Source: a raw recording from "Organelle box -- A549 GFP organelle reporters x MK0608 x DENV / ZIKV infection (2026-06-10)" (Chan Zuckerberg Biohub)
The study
Live A549 human lung adenocarcinoma cells carrying one GFP organelle marker and one mCherry virus reporter were imaged by spinning-disk confocal, with or without dengue or Zika virus, in MK-0608 (an inhibitor of viral genome replication) or DMSO vehicle.

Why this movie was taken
It is one field of well D6 (Zika virus plus 30 µM MK-0608), from a collection comparing infected and uninfected, drug and vehicle wells. It was not chosen for what it shows. Top left: GFP-G3BP1, a stress granule marker. Top right: label-free phase, one plane. Bottom left: mCherry pAL17, a ZIKV translocation sensor; from general knowledge, such sensors are anchored in the endoplasmic reticulum and move into the nucleus once cut by viral protease. Bottom right: merge, GFP green, mCherry magenta. Four frames, 0, 6, 12 and 18 h after the first; filming began a few hours after virus was added. Virus dose and time of drug addition are not given. 0.352 µm per pixel. GFP is a maximum projection that may not span the whole cell depth; gamma 0.7, bright parts can saturate; no bleaching, drift or focus correction. Cells can move, divide or detach unseen between frames.

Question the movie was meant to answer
With virus and MK-0608 present, do the distributions of G3BP1 and of the sensor change over 18 h, and in which cells?

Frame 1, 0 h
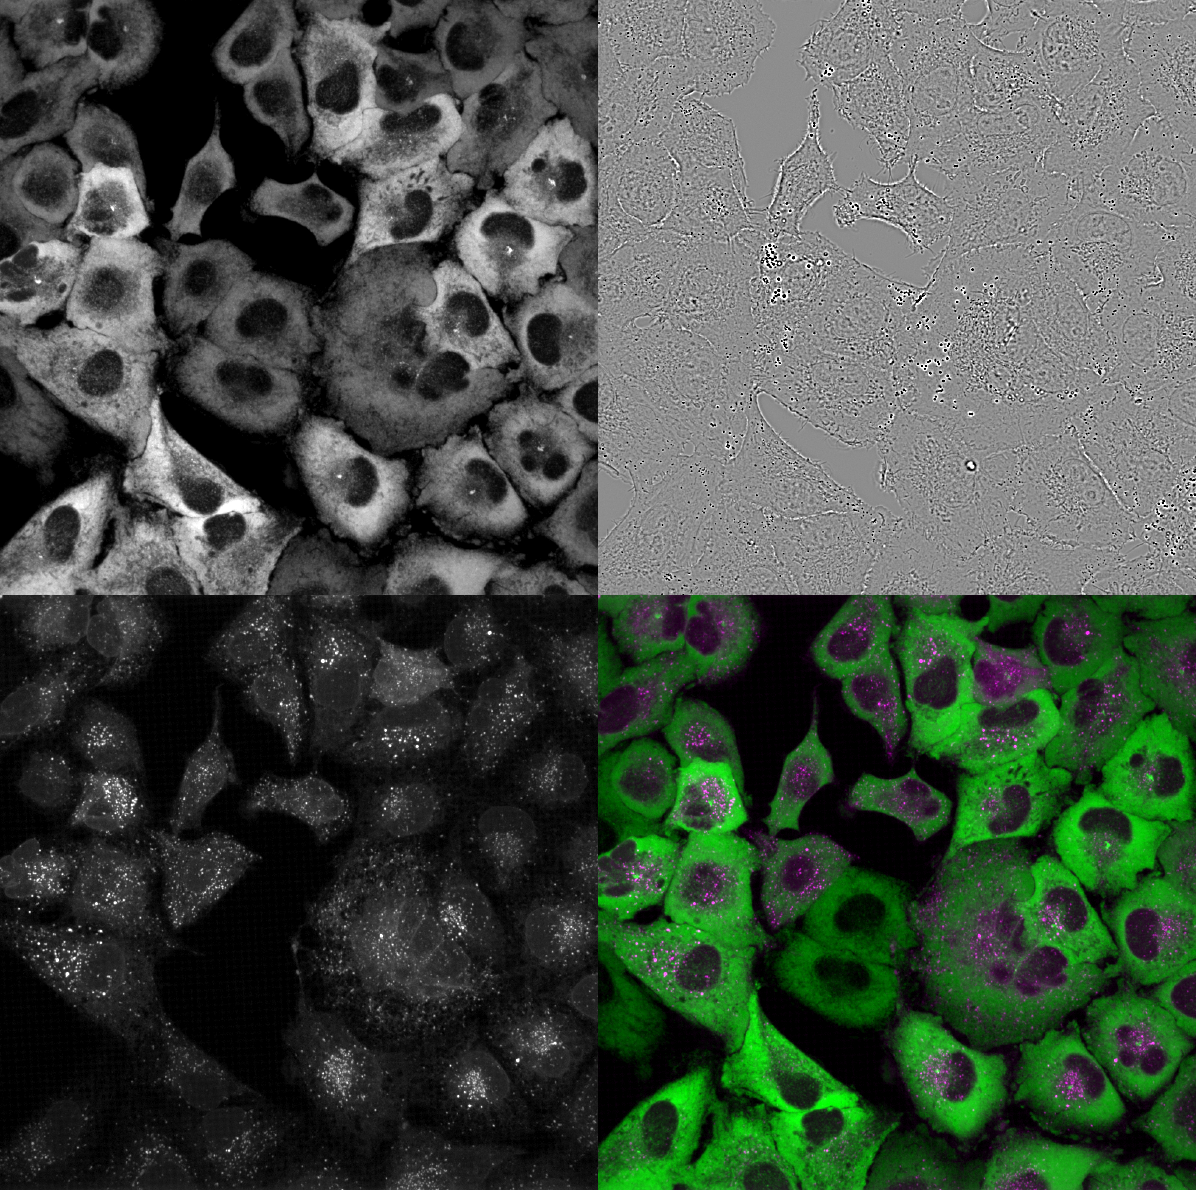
These A549 epithelial cells report on two steps of Zika infection. Zika's RNA genome is translated at the endoplasmic reticulum, where the viral protease would cut the sensor and free mCherry to enter the nucleus. MK-0608 blocks genome copying, so little protease should accumulate beyond what incoming genomes encode. G3BP1 is a cytosolic RNA-binding protein that condenses with stalled mRNAs into stress granules when translation initiation is inhibited, for instance after PKR senses double-stranded RNA. In other work, Zika often dampens that response.

At this point G3BP1 is mostly dispersed: it fills the cytoplasm and is largely excluded from nuclei, at levels that differ between cells. Several cells hold one or two compact G3BP1 foci beside the nucleus. Stress granules are usually numerous and scattered, so these may be aggregates or pericentrosomal accumulations. The sensor sits mainly in cytoplasmic puncta, often clustered near the nucleus, perhaps in lysosomes, where mCherry resists degradation. Some nuclei carry a faint sensor signal, which may be baseline, and two adjoining central cells have almost none, so they could not report infection. The monolayer is spread and attached, and includes a giant cell with several nuclei or nuclear lobes. No cell shows clear sensor translocation, but that does not establish which cells took up virus.

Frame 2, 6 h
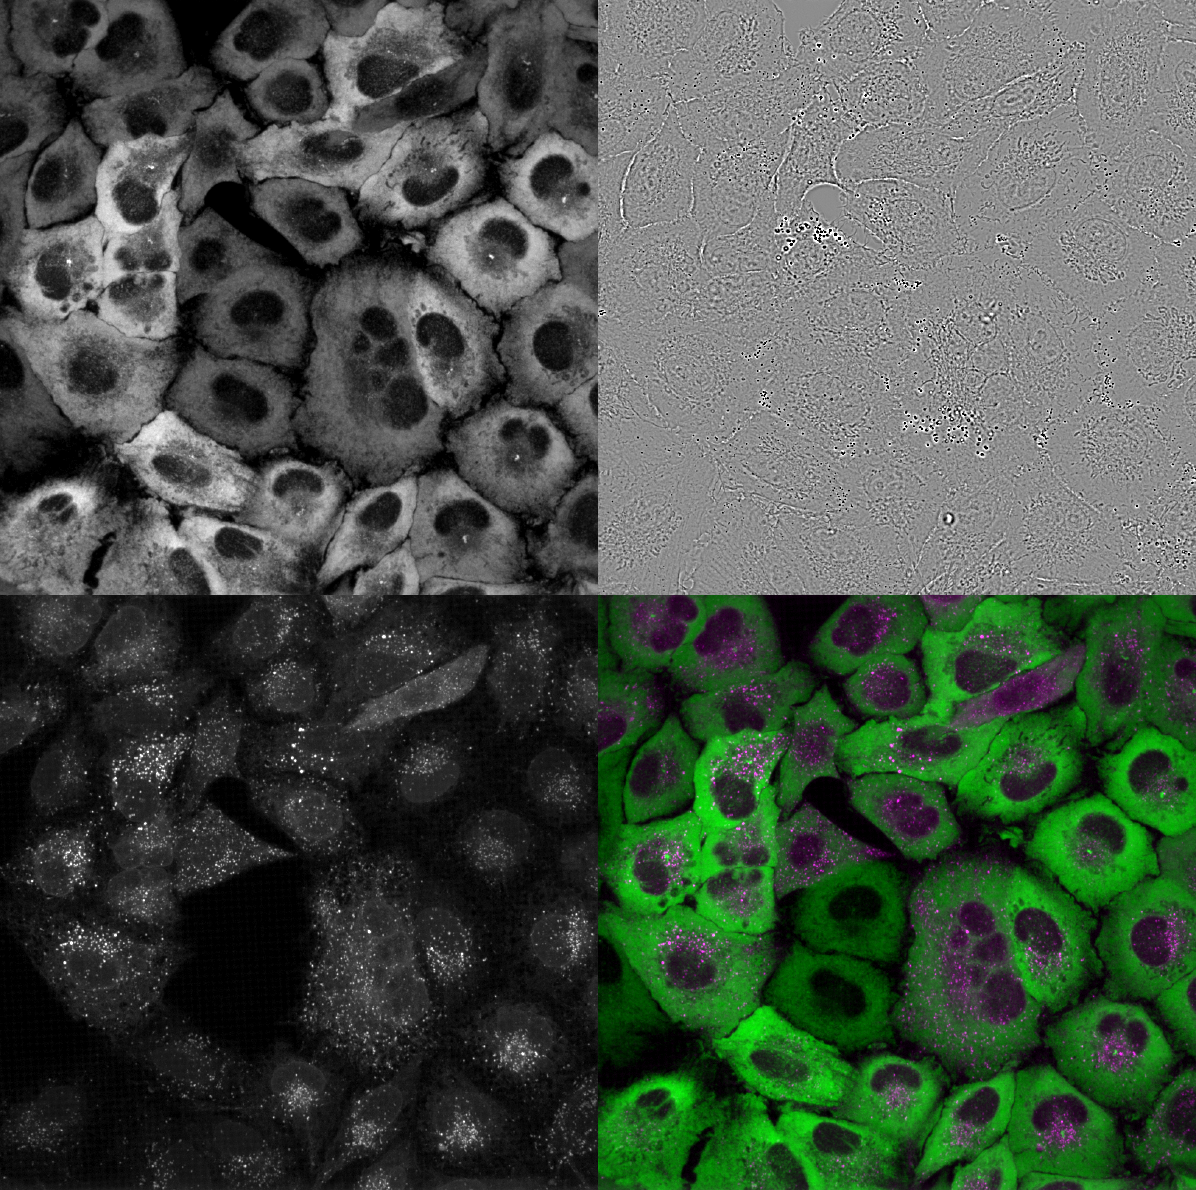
The monolayer is closing its gaps while neither reporter shows a clear infection response. Spindle-shaped cells have broadened into the open spaces, leaving only a narrow gap near the centre, so these cells can still spread and move. On the left, two small, G3BP1-rich cells now share a straight border where one similar cell lay; they are probably its daughters, though division was not seen.

G3BP1 remains dispersed. The same kind of one or two foci sits beside the nucleus, several in the hollow of a kidney-shaped nucleus where the centrosome often lies. Uninfected wells show such foci too, so they are not an infection response; pericentrosomal accumulation is likely but unproven.

The sensor is still mostly punctate, and the two sensor-poor cells remain dark. One elongated cell near the top carries diffuse sensor through its body, but it already did at 0 h and its nucleus does not stand out. About a fifth of nuclei are at least 1.5 times brighter than nearby cytoplasm, no more than at 0 h. In one infected field without drug about half already are at this time, which fits MK-0608 holding viral protein production back, although a lower dose reaching these cells cannot be excluded.

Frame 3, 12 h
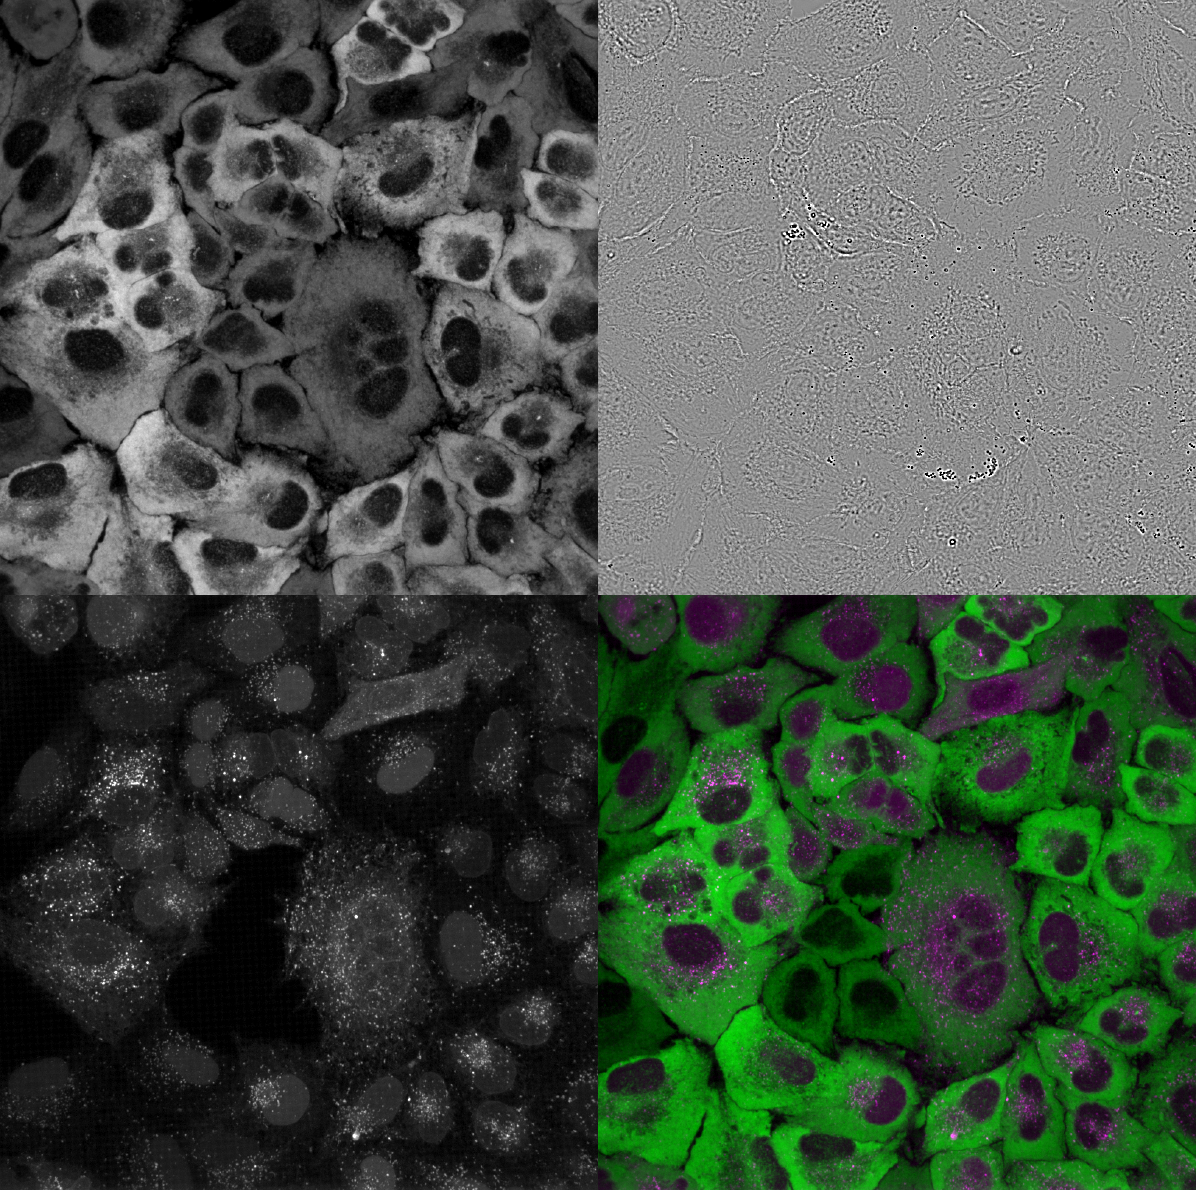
The cells keep dividing, and the sensor now shows a modest nuclear shift. Four smaller sensor-poor cells fill the area of the former two, so each parent probably divided and passed on its lack of reporter. New closely paired cells elsewhere also suggest division, one cell at the upper left edge has rounded and lost its G3BP1-free nuclear zone as in mitosis, and the central gap has closed. The population is therefore not arrested or visibly dying.

In many cells the nucleus now stands out as an even sensor-bearing disc above the cytoplasm, including the cell beside the giant cell, which seems not to have divided. About two-fifths of nuclei are at least 1.5 times brighter than nearby cytoplasm, against a fifth at 6 h. Uninfected wells, with or without MK-0608, show no such rise over 18 h, so drug, imaging or slow baseline leak does not explain it. Viral protease is probably cutting the sensor: translation of incoming genomes, or incomplete block of replication, has supplied enough of it. Puncta persist, so only part of the mCherry has moved.

G3BP1 stays dispersed, with only a few foci beside nuclei and no scattered granules. Any viral RNA present has not triggered visible stress-granule assembly at this time point, although one infected field without drug already has many granule-bearing cells.

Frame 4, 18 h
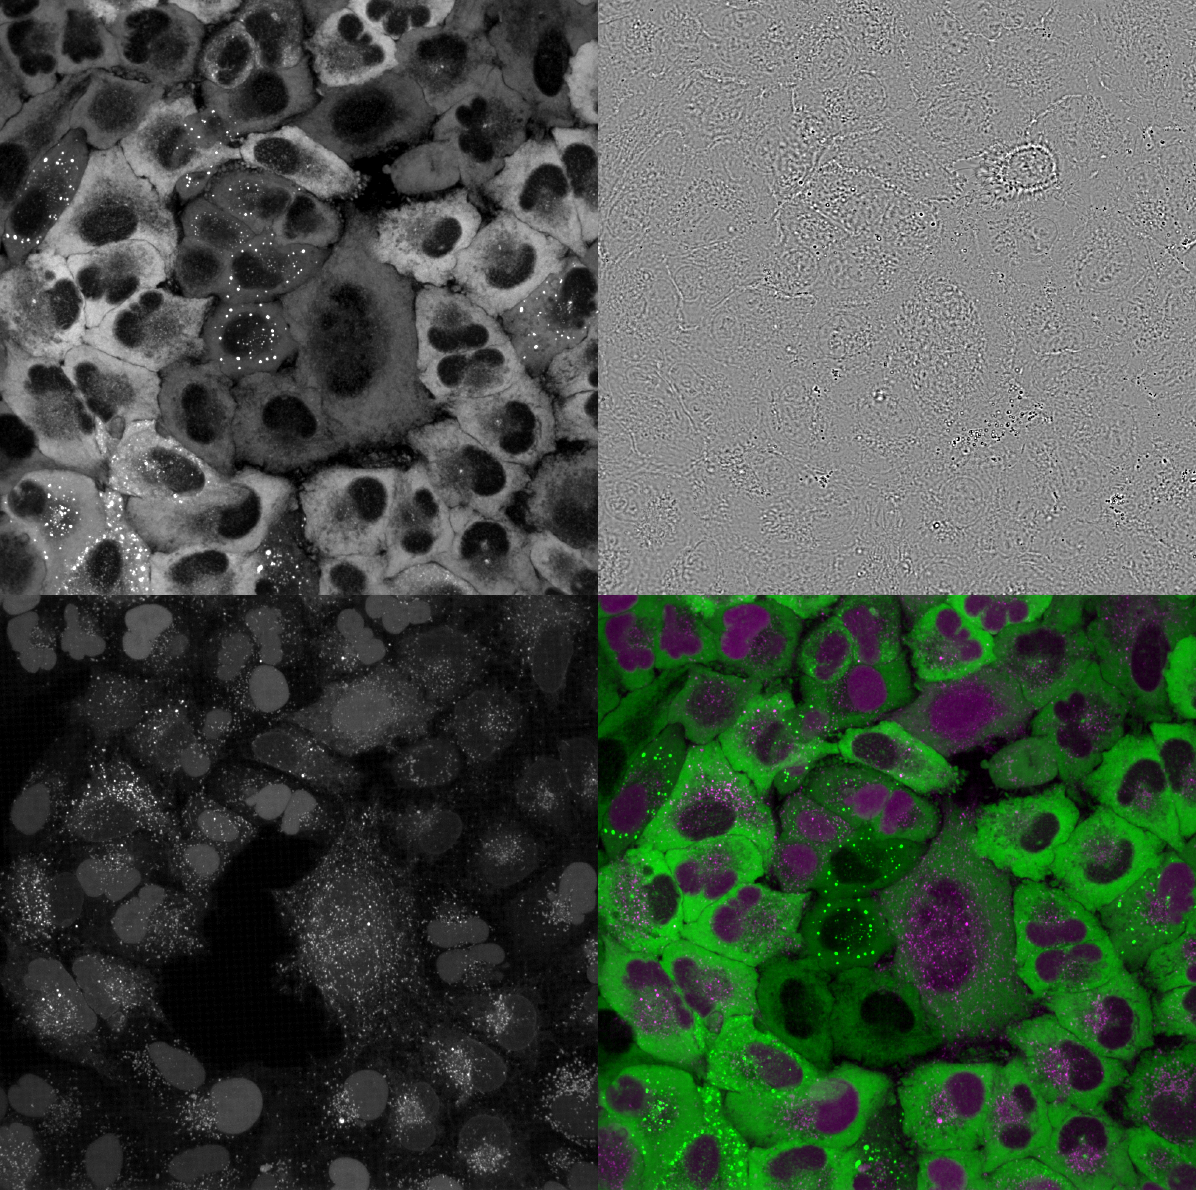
A subset of cells has now condensed G3BP1 into stress-granule-like foci, a break from the dispersed pattern held through 12 h. About a dozen cells, mostly in patches of neighbours, carry many discrete cytoplasmic granules, unlike the earlier one or two foci beside the nucleus; other cells, including the giant cell, keep G3BP1 dispersed. Translation initiation has probably stalled in the granule-bearing cells. Infection is the likely cause: uninfected wells imaged the same way, with or without MK-0608, form no such granules over 18 h, while infected cells without drug form them earlier and in more cells. PKR sensing viral RNA that escaped the drug is a good candidate, but nothing here reports PKR. Six-hour sampling hides when granules began and whether they cycle.

Nuclear sensor has strengthened: about two-thirds of nuclei now exceed nearby cytoplasm by at least half, including what is probably the formerly elongated cell near the top. Cleavage is the broader response. Granule-bearing cells that make the sensor have filled nuclei, but many equally labelled nuclei belong to granule-free cells. Two of the four sensor-poor cells have granules, so they are probably infected although the sensor cannot show it. One cell near the top right has rounded and lost its G3BP1-free nuclear zone, suggesting mitosis or early death.

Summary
Zika RNA is translated at the endoplasmic reticulum, where viral protease would cut the sensor and release mCherry to the nucleus. Viral RNA can also activate PKR, which stalls translation initiation and lets G3BP1 condense into stress granules. MK-0608 should limit both by blocking genome copying. At 0 and 6 h G3BP1 is dispersed, apart from one or two foci beside some nuclei that uninfected cells also have, and the sensor is mostly in puncta. The cells spread into the gaps and probably divide; by 12 h four small sensor-poor cells occupy the place of two. The share of nuclei at least 1.5 times brighter in sensor than nearby cytoplasm goes from a fifth at 6 h to about two-fifths at 12 h and two-thirds at 18 h, while puncta persist. Only at 18 h do about a dozen cells show many discrete, stress-granule-like G3BP1 foci. Uninfected wells show neither change, so both probably follow infection. An infected field without drug shows both sooner, so MK-0608 seems to delay the infection response rather than abolish it, while the cells keep growing.

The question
Yes, both distributions change, in that order. The sensor becomes more nuclear in many cells by 12 h and strongly so in some by 18 h. G3BP1 goes from dispersed (0, 6 and 12 h) to granular in a subset at 18 h, including cells at the left edge and lower left, near the centre and at the right, often as neighbours. Granule-bearing cells that make the sensor have sensor-filled nuclei, but many such nuclei lie in granule-free cells, and the sensor-poor cells cannot report cleavage. Three uninfected fields, two with MK-0608 and one with vehicle, show no nuclear rise and no scattered granules over 18 h, which argues against drug or imaging as the cause. In the infected vehicle field compared, about half the nuclei are sensor-bright by 6 h and many cells have granules by 12 h. The onset also varies within the drug well: another of its fields has a few granule-bearing cells at 6 h. Few fields were compared, and neither viral RNA nor PKR activity is reported, so viral RNA staining and replicate wells are still needed.

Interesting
1. Granules may follow lineage or neighbourhood. At 18 h both upper sensor-poor cells have granules and both lower ones lack them; each pair probably came from one parent. Daughters may have inherited viral RNA, or virus may be shared locally, since sensor-bearing cells just above also have granules. Confidence is low with two inferred families. Test with frequent imaging, lineage tracking and viral RNA FISH.

2. Sensor release seems to come first and to be broader than granules. Of 38 granule-free nuclei sampled at 18 h, about half are as sensor-filled as those of granule-bearing cells. Leak without protease is unlikely, because uninfected nuclei do not fill. Zika may suppress granules in most cells (in infected Huh7 cells only about 1 to 25% had granules at 24 h, depending on the marker, PMC6613768), or granules may come and go between frames. The mismatch is fairly secure; its cause is not. Test with imaging every few minutes, an NS3 protease inhibitor and PKR knockout.

3. The drug may be leaky at this dose. MK-0608 (7-deaza-2'-C-methyladenosine) half-inhibits Zika at roughly 6 to 20 µM in most Vero cell assays (PMC4862633), so 30 µM is only a few-fold higher and some genome copying could continue. Alternatively, incoming genomes alone make enough protease. Confidence is moderate for delay and low for its mechanism. Test with a dose series, staining for double-stranded RNA, and a replication-dead genome.

